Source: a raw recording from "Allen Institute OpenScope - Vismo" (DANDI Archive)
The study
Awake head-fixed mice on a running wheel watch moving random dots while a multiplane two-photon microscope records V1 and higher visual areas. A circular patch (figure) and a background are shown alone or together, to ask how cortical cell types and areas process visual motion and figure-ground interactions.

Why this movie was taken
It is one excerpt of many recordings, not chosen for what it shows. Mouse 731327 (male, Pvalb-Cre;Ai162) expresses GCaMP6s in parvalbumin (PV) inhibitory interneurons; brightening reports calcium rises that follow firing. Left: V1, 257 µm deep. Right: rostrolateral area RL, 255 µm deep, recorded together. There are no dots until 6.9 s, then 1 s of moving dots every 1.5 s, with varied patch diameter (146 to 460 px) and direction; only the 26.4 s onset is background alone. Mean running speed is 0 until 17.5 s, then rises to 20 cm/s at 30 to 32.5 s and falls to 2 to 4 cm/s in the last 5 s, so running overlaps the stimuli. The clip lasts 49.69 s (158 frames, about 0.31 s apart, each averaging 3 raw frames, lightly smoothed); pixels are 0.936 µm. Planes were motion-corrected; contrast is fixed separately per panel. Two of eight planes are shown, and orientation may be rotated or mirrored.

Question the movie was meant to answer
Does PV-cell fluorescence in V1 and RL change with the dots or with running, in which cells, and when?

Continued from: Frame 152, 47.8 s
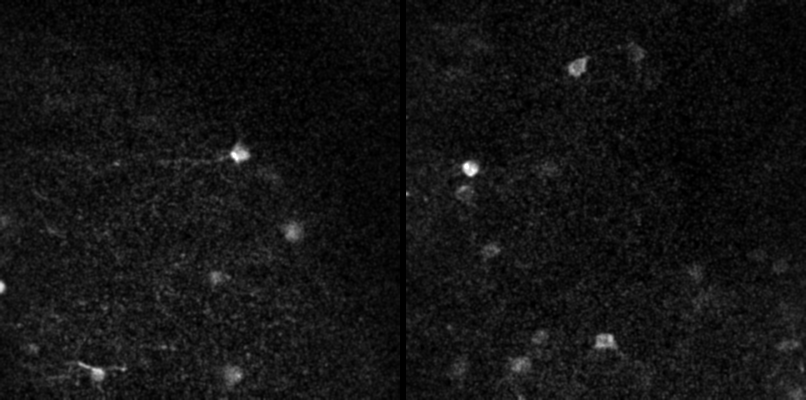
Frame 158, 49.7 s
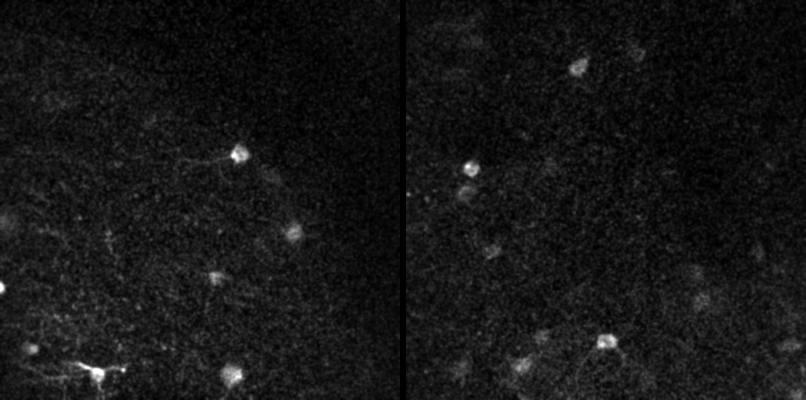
V1 PV interneurons regain activity late in the clip while the mouse runs only slowly, so faster running is not needed. The process-bearing cell's soma and arms brighten from 48.1 s, during the 47.4 to 48.4 s presentation, and the round soma more than doubles by 49.4 s; a small soma on the cell's other side also brightens. Neuropil climbs through the gap and into the dots that begin at 48.9 s. Both presentations pair the largest patch with background dots, whereas the preceding patch alone produced no such rise. Dot-driven excitation could therefore recruit this cluster, with slow GCaMP6s decay bridging the gap. The upper V1 soma gains briefly and falls back as its long process shortens, so depth may contribute.

In RL, the compact soma loses about a third and its dark centre returns, while the lower cell brightens and shows paired processes from 48.7 s. Opposite changes in neighbouring cells leave the plane and cell-specific firing both possible.

Overall, V1 activity tends to rise when the background moves and to fall with a patch alone, on top of a slower rise during running. RL shows no such consistent pattern, and its compact cell instead follows running speed most closely.

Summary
Parvalbumin interneurons pool local excitation and, in other work, rapidly inhibit pyramidal somata; here GCaMP6s reports their slower calcium. Cells in V1 and RL dimmed from 0 to 6.3 s, while the mouse was still and no dots were shown. After dots began at 6.9 s, V1 neuropil and the upper soma rose, sagged through a patch-alone presentation at 9.9 s, and peaked at 12.0 to 12.7 s. They fell to a low at 15.5 to 15.8 s and then recovered, beginning before running was recorded.

Around running onset, V1 brightened strongly and several RL cells joined by 20.6 s, plausibly through arousal and local excitation. The RL compact soma rose mainly from 22.5 to 25.3 s and fell from about 40 to 45.6 s as the mouse slowed. A neighbouring RL cell brightened about fourfold within a second after 32.3 s and decayed over several seconds. V1's process-bearing cell and round neighbour brightened again from 48.1 s. Shared tissue shifts and changing processes show that sampling depth contributed, but faint stationary puncta stayed fairly steady, so depth is unlikely to explain the severalfold changes.

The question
The movie answers this partly. V1 fluorescence changes with the dots, and the background matters most. V1 neuropil, after subtracting the faint panel-wide lift that could be stray screen light, rose in 16 of 21 presentations that included background dots but in only 2 of 8 with a patch alone. The process-bearing and round somata showed the same contrast, and neuropil and the round soma rose with the background-alone onset at 26.4 s. RL neuropil and its compact soma showed no such contrast.

Running also goes with slower changes. The RL compact soma followed speed closely across the clip (r = 0.97 in 2.5 s averages), and the V1 upper and round somata did so less closely (0.85 and 0.83). In other work, locomotion raises activity in nearly all V1 PV cells [PMC5946730]. However, this is one running bout, tissue position shifted with it, and V1 also rose during slow running at the end, so the cause of the slow changes is not settled.

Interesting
1. V1 PV cells tend to rise with moving background and fall with a patch alone. Their receptive fields may lie outside the patch; in other work, PV cells centred on a stimulus respond best to small ones [PMC5946730]. In other recordings of this mouse, one nearly still session shows the same contrast, another a weaker trend, and a third does not. Confidence is moderate for the contrast, low for the cause. Mapping receptive fields and repeating each condition would test it.

2. The RL compact soma follows running speed rather than dots, although it also rose once while the mouse was still (9.8 to 12.0 s). It may receive strong arousal-related input. Confidence is moderate for the correlation, low for the cause, because lateral and probably depth shifts accompany running and its signal nears the top of the contrast range. Several running bouts on a blank screen, with a calcium-insensitive red marker, would test this.

3. The RL cell beside the compact soma brightens within 0.5 s of the patch-alone onset at 32.4 s, then decays with a half-time near 3 s while its shape and place hold. This looks like a genuine burst of activity. Confidence is fairly high for activity, low for a stimulus cause, since other patch-alone presentations gave no such response. Repeats of that patch, still and running, would test it.

